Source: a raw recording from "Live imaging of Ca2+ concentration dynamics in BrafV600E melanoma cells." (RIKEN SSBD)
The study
The authors ask what triggers Ca2+ transients in mouse tumour cells, used as a proxy for prostaglandin E2 secretion. The collection includes intravital tumour imaging, whole-mouse bioluminescence and cultured-cell movies like this one.

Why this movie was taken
It is one of a set of 3-minute recordings of parental or Tbxa2r-knockout cells, taken in sequence in six dishes. Here, serum-starved BrafV600E mouse melanoma cells lacking the thromboxane A2 receptor express GCaMP6s and are given 100 nM I-BOP, an agonist of that receptor. The moment of addition is not recorded (inferred: around the start). Inferred earlier steps in this dish: medium only 8 min before, 10 nM I-BOP 4 min before; no washout is recorded. Wide-field, 40x, 0.568 µm per pixel; 19 frames about 10 s apart (4 s exposure), 0 to 180 s; binned 5 x 5, lightly smoothed. Left: GCaMP6s in grey, brighter when cytosolic Ca2+ rises. Right: dF/F of the same field, black (0) through red and yellow to white (1 or more). F is each pixel's 20th percentile over the movie, with field-wide brightness changes subtracted; movement and focus shifts also appear in dF/F, and a rise lasting the whole movie does not.

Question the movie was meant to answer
Does cytosolic Ca2+ change in cells lacking the thromboxane A2 receptor when 100 nM I-BOP is added, and if so, in which cells and when?

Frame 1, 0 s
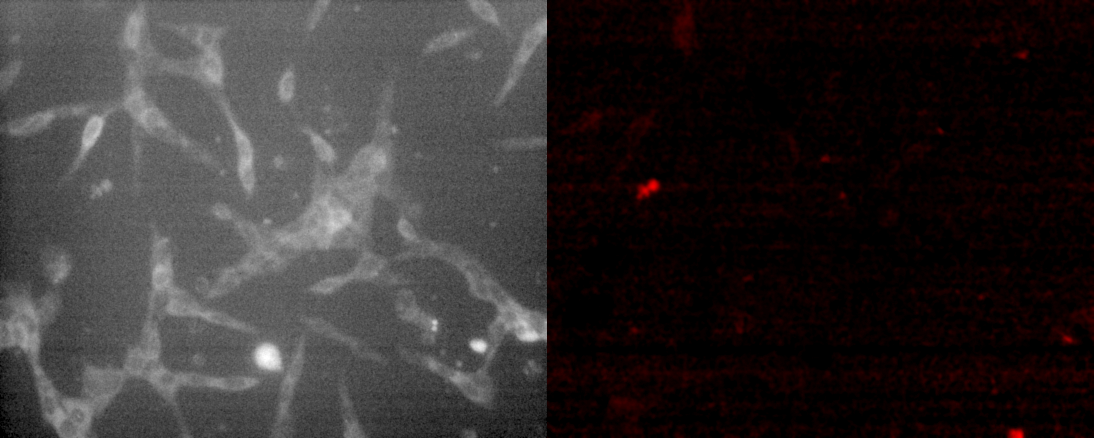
These BrafV600E melanoma cells lie as spindles and branched, touching clusters, and their cytosolic GCaMP6s reports Ca2+ in each. The thromboxane A2 receptor, which I-BOP activates at nanomolar doses, couples through Gq to phospholipase C, whose product IP3 releases stored Ca2+ (PMC13039517). Store-operated entry can then prolong the rise. In kidney epithelial cells, Ca2+ transients activate cytosolic phospholipase A2 and trigger PGE2 discharge, though only about a tenth of transients do so (PMC10945702), which is probably why the authors read Ca2+ as a proxy.

These cells lack the receptor, so I-BOP should have nothing to engage. A synchronous rise would point to another target or to the mechanical effect of adding it; scattered single-cell transients could be spontaneous activity.

At 0 s almost no cell stands out in dF/F, but this is not a naive baseline. In the preceding 10 nM recording of this same field, more than a dozen cells raised Ca2+ in the last 70 s or so. Most are now close to their level before that activity, although the spindle below the upper branched cell, one of the strongest responders, may still be partly raised. The cell at the top of the upper-left branch, bright at the end of that recording, is slightly elevated, probably the tail of that rise. The strongest dF/F comes from a drifting speck cluster beside a spindle cell. The very bright rounded bodies barely register, so their brightness is steady; they are possibly dying cells.

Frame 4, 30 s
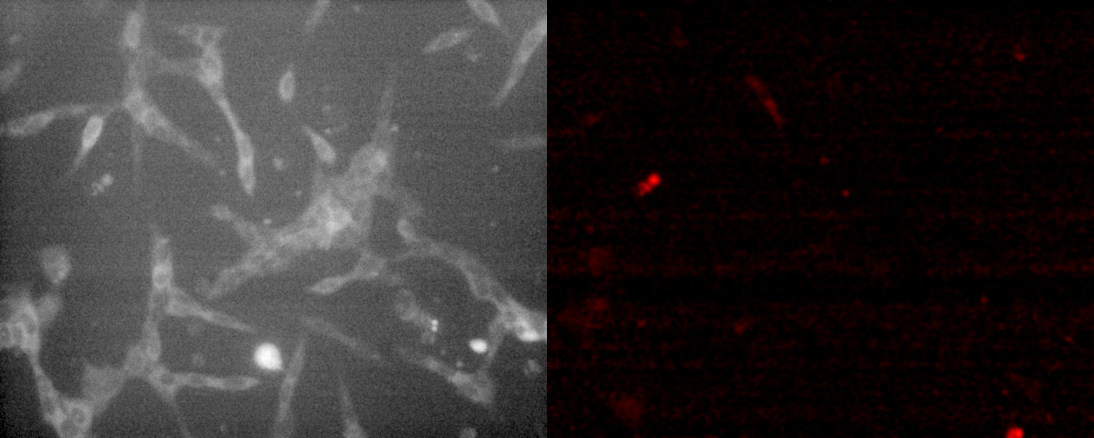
The receptor-less cells give no shared Ca2+ rise in the first 30 s. The central cluster and most spindles remain flat in dF/F, even where cells touch, so there is no sign of Ca2+ spreading between neighbours. In other cells, Gq-coupled receptors usually release stored Ca2+ within seconds to tens of seconds, so this silence fits a missing I-BOP target. It is weak evidence, however: the moment of addition is unknown, and the same cells were also quiet for about the first 100 s of the 10 nM recording before many became active.

The elevation in the uppermost cell has largely gone by 10 s, as expected if it was the tail of the earlier rise. At 30 s the slender process running from the base of the upper branched cell to the spindle below it brightens along its length, its contrast with the surroundings rising by more than half. The change is well above the frame-to-frame flicker, but a local Ca2+ rise and movement of more sensor into a thin structure would look alike. A small cell beside the left-edge cluster is also slightly raised; the few other faint patches are near the flicker.

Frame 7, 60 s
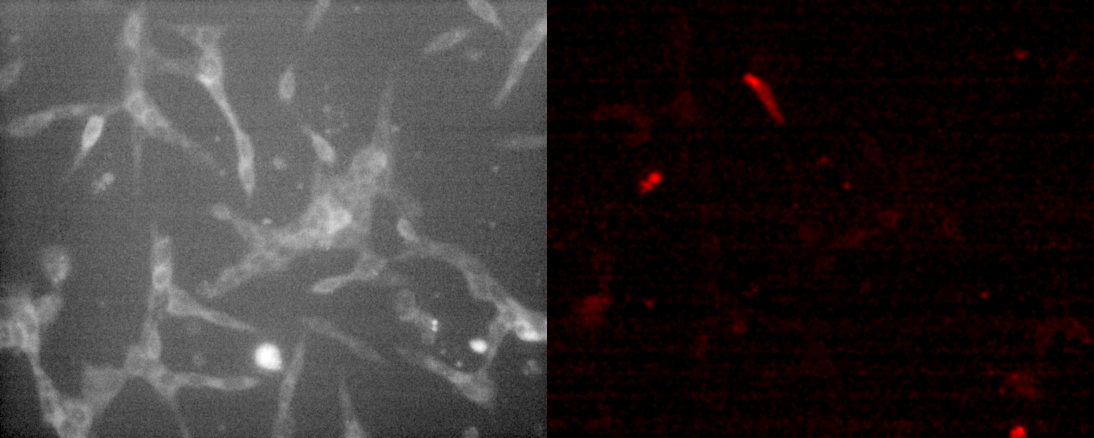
The knockout cells still show no shared Ca2+ response. From 30 to 60 s the signal is confined to one process and one small cell. The process bridges the upper branched cell and the spindle below it; because a whole-cell Ca2+ rise in that spindle extended up it in the 10 nM recording, at least its lower part probably belongs to the spindle. Its middle stretch doubles in contrast by 50 s and then levels off, while the end against the upper cell keeps brightening to 60 s. Neither cell body joins in.

That pattern fits poorly with a store-release transient, which usually peaks within seconds and spreads through the cytoplasm. The middle stretch brightens without widening, which argues against simple thickening and allows a slow local Ca2+ entry; the upper end broadens slightly, as if cytoplasm carrying sensor were moving there. Without a second, Ca2+-insensitive signal, the two cannot be separated.

The small cell beside the left-edge cluster more than doubles its contrast, peaking at 50 s and still high at 60 s: a modest single-cell Ca2+ rise, or a small movement toward focus. The faint patches elsewhere at 60 s coincide with a brightening of cells and cell-free background alike, so they are probably a change in illumination.

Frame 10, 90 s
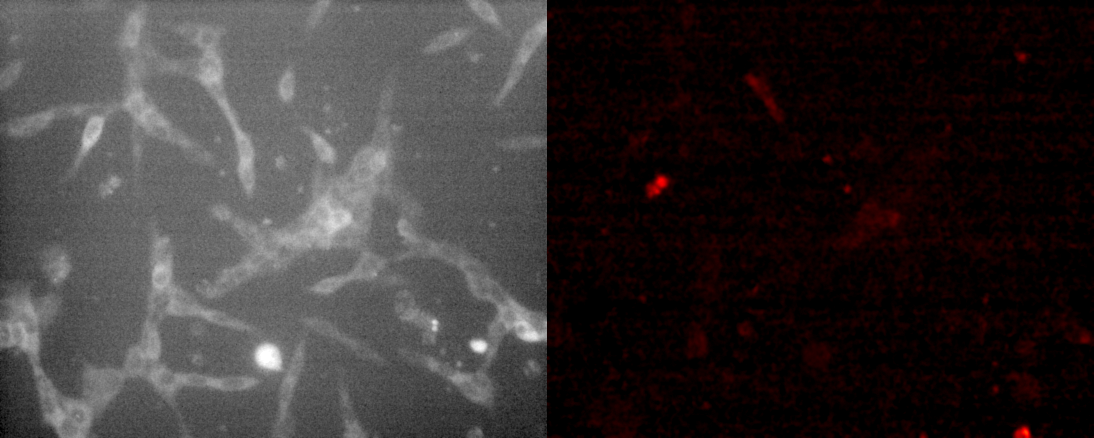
One cell in the central cluster produces a modest Ca2+ rise while the rest of the receptor-less population stays quiet. Its compact body begins to brighten in GCaMP6s at 60 s, peaks at 70–80 s and is only partly down at 90 s. A rise over 10–20 s confined to one cell body fits store release through IP3 receptors, probably spontaneous, since a response to I-BOP acting through a shared receptor should recruit many cells, and parental cells recorded with no addition also give isolated single-cell transients.

By 90 s the signal is fainter but covers more of the cluster. Ca2+ or IP3 may be passing to touching neighbours through gap junctions, or ATP may be released. The whole field, including cell-free areas, is also brighter at 90 s, so part of this spread is probably a change in illumination.

The process between the upper branched cell and the spindle fades steadily from 60 to 90 s. This reversal fits a slow local Ca2+ rise or a temporary movement of cytoplasm better than lasting growth. The small left-edge cell is back at its starting level by 80 s, so its rise lasted about 50 s.

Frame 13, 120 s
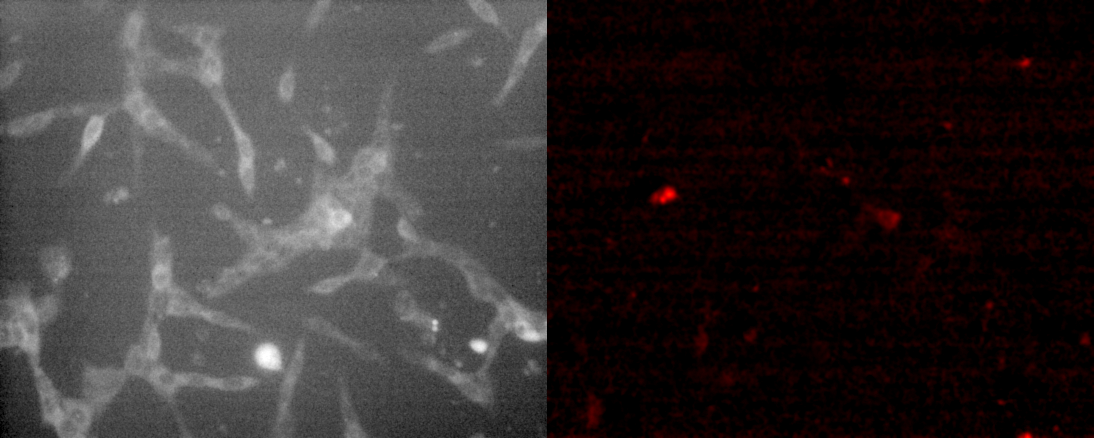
One cell in the central cluster raises its cytosolic Ca2+ again, while the population as a whole still shows no response two minutes in. The compact body, apparently the one that peaked at 70–80 s, is faint at 100 s, brighter in GCaMP6s at 110 s and still elevated at 120 s. A second peak about 30 s after the first suggests spontaneous IP3-driven release and refilling of the store; in other melanoma cells, Ca2+ oscillations depend on STIM1 and Orai1 (PMC4991353). Two small rises do not establish an oscillation. The weak signal across its neighbours shrinks as this body brightens, which weakens my idea of Ca2+ or IP3 passing between them.

The process between the upper branched cell and the spindle fades to baseline by 120 s without either body joining in. The whole episode lasted about 90 s, which fits slow local Ca2+ entry or a reversible movement. A faint rise at the lower-left edge at 110–120 s could be either Ca2+ or cell movement. By this time in the 10 nM recording many of the same cells were active, so a tenfold higher dose is producing less activity, not more. That is hard to reconcile with a simple dose-dependent action of I-BOP, although the earlier activity could have left the cells less responsive.

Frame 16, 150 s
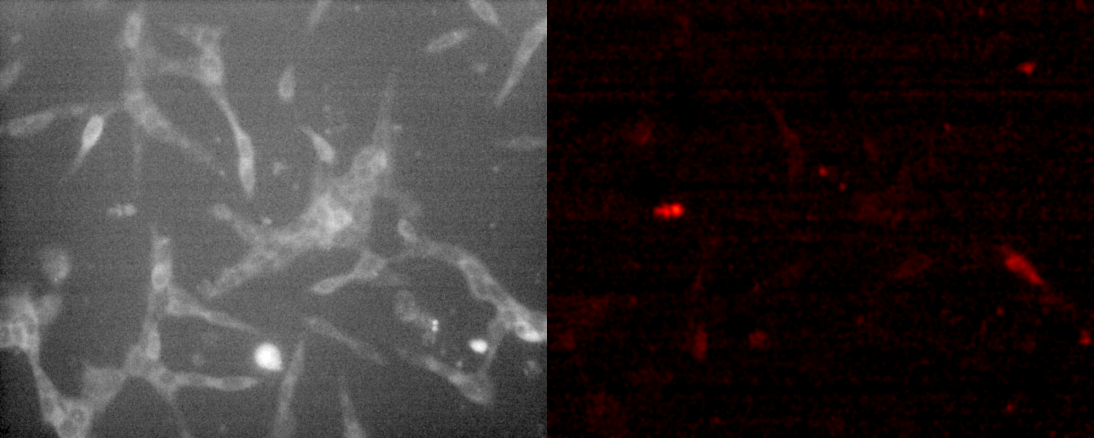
One elongated cell in the chain running from the central cluster toward the right edge now produces the clearest whole-cell Ca2+ transient so far. It is at baseline at 130 s, but by 140 s GCaMP6s has brightened along its whole body, and at 150 s it is slightly stronger and extends faintly down the chain. Onset within about 10 s throughout one cell body, without obvious displacement, fits IP3-driven store release, and Ca2+ entry may help hold it up. With most neighbours quiet, and with isolated transients also seen in parental cells given nothing, it is more likely spontaneous than a direct I-BOP response. Its lateness alone does not show this, because the drug's arrival is not recorded.

The compact body in the central cluster returns near baseline by 130–140 s, ending its second small rise.

At 150 s the process and upper part of the spindle below the upper branched cell, the central cluster and several left-side cells all brighten faintly. Cells and cell-free background brighten by similar proportions in this frame, so most of the shared component is probably a change in illumination, not a population Ca2+ response.

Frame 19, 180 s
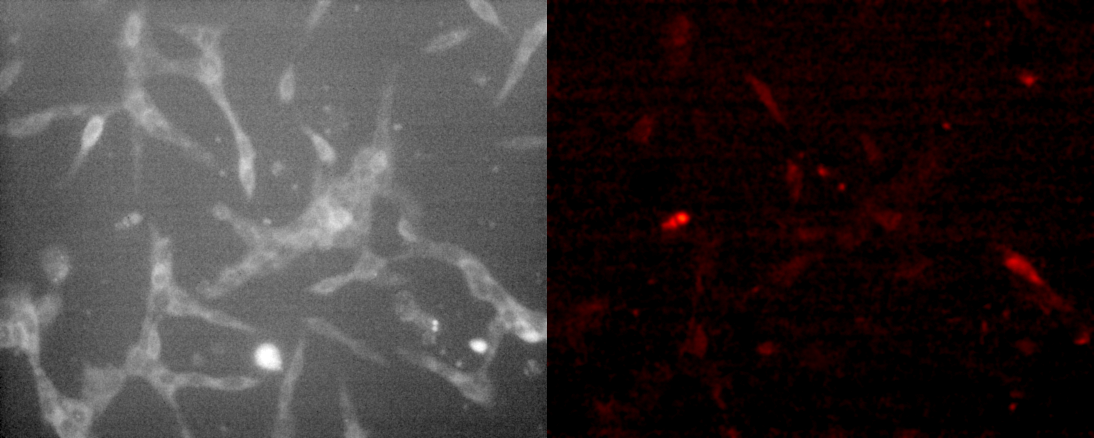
The elongated cell near the right edge holds its Ca2+ up to the end of the movie, and a second cell now fires. The elongated cell's GCaMP6s signal dips slightly at 160 s, then recovers and stays high at 170–180 s, at least 40 s after onset. Such a plateau suggests Ca2+ entry, probably store-operated, or repeated release; its decay is not recorded. A cell cut by the top edge of the field brightens as strongly at 160–170 s and is back near baseline at 180 s, a brief transient with no matching change in its nearest neighbour. The compact central cell rises weakly a third time around 170 s.

The process between the upper branched cell and the spindle brightens again, about half as strongly as at 60 s, while the spindle's lower half brightens separately by 180 s. This uneven pattern fits movement or local Ca2+ entry better than a wave.

The uppermost cell and the small left-edge cell rise modestly, but most of the faint signal in the cluster follows a field-wide brightening. Overall, activity is sparse and unsynchronised. It is much less than in the 10 nM recording of this same field and resembles the isolated transients of parental cells given nothing, so it gives no sign of a response to I-BOP. A parental response would be needed to show that this I-BOP was active.

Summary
The thromboxane A2 receptor acts through Gq and phospholipase C to make IP3, which releases stored Ca2+ (PMC13039517); store-operated entry can prolong the rise. These melanoma cells lack that receptor, and their GCaMP6s shows mostly steady Ca2+ for three minutes, broken by a few local events. From about 30 to 110 s, a process bridging the upper branched cell and the spindle below brightens and fades, strongest near 60 s, while both bodies stay flat; this could be slow local Ca2+ entry or movement. A small left-edge cell rises from 30 to 70 s. A compact cell in the central cluster gives small rises at 70–80 s and 110–120 s, and a weaker one near 170 s. The clearest event begins at 140 s, when an elongated cell near the right edge brightens along its body and stays elevated to 180 s. A cell at the top edge fires at 160–170 s. Faint signals across other cells from 150 s largely follow a field-wide brightening.

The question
The receptor-less population shows no strong, synchronous Ca2+ response to 100 nM I-BOP. The convincing whole-cell rises are isolated: the elongated cell (140–180 s), the top-edge cell (160–170 s) and, more weakly, the compact cell (see 90, 120, 150 and 180 s). Parental cells recorded with no addition also give isolated transients, so these look spontaneous. However, in the 10 nM recording of this same field just before, more than a dozen cells raised Ca2+ from about 110 s. The knockout is therefore not silent, and its activity does not increase with dose; that argues against a direct I-BOP action, but a handling effect or altered responsiveness after that episode is not excluded. The movie answers partly: the addition time is unrecorded, there is no naive baseline, and dF/F would hide a rise lasting throughout. Parental cells given I-BOP must show that the drug was active.

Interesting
1. The field was far more active at 10 nM than at 100 nM. Spontaneous bursts shared by many cells, disturbance by the addition, or store depletion and desensitisation after the first episode could explain it. I am confident of the difference, not of its cause; fresh dishes given each dose or vehicle, with addition marked and recording for 10–20 minutes, would separate them.

2. The bridging process brightens without either cell body, then again more weakly by 180 s. It could be a Ca2+ compartment with its own entry channels, perhaps mechanically gated. Confidence is low: its middle brightens without widening, but its upper end broadens. A Ca2+-insensitive co-expressed protein and a mechanosensitive-channel blocker would test this.

3. The compact cell rises repeatedly while the elongated cell holds a plateau for at least 40 s. Both may be spontaneous IP3-driven release with different amounts of store-operated entry; melanoma Ca2+ oscillations can depend on STIM1 and Orai1 (PMC4991353). Confidence is low with so few events; record for 20–30 minutes with vehicle, then block phospholipase C, and separately remove external Ca2+ or block Orai.

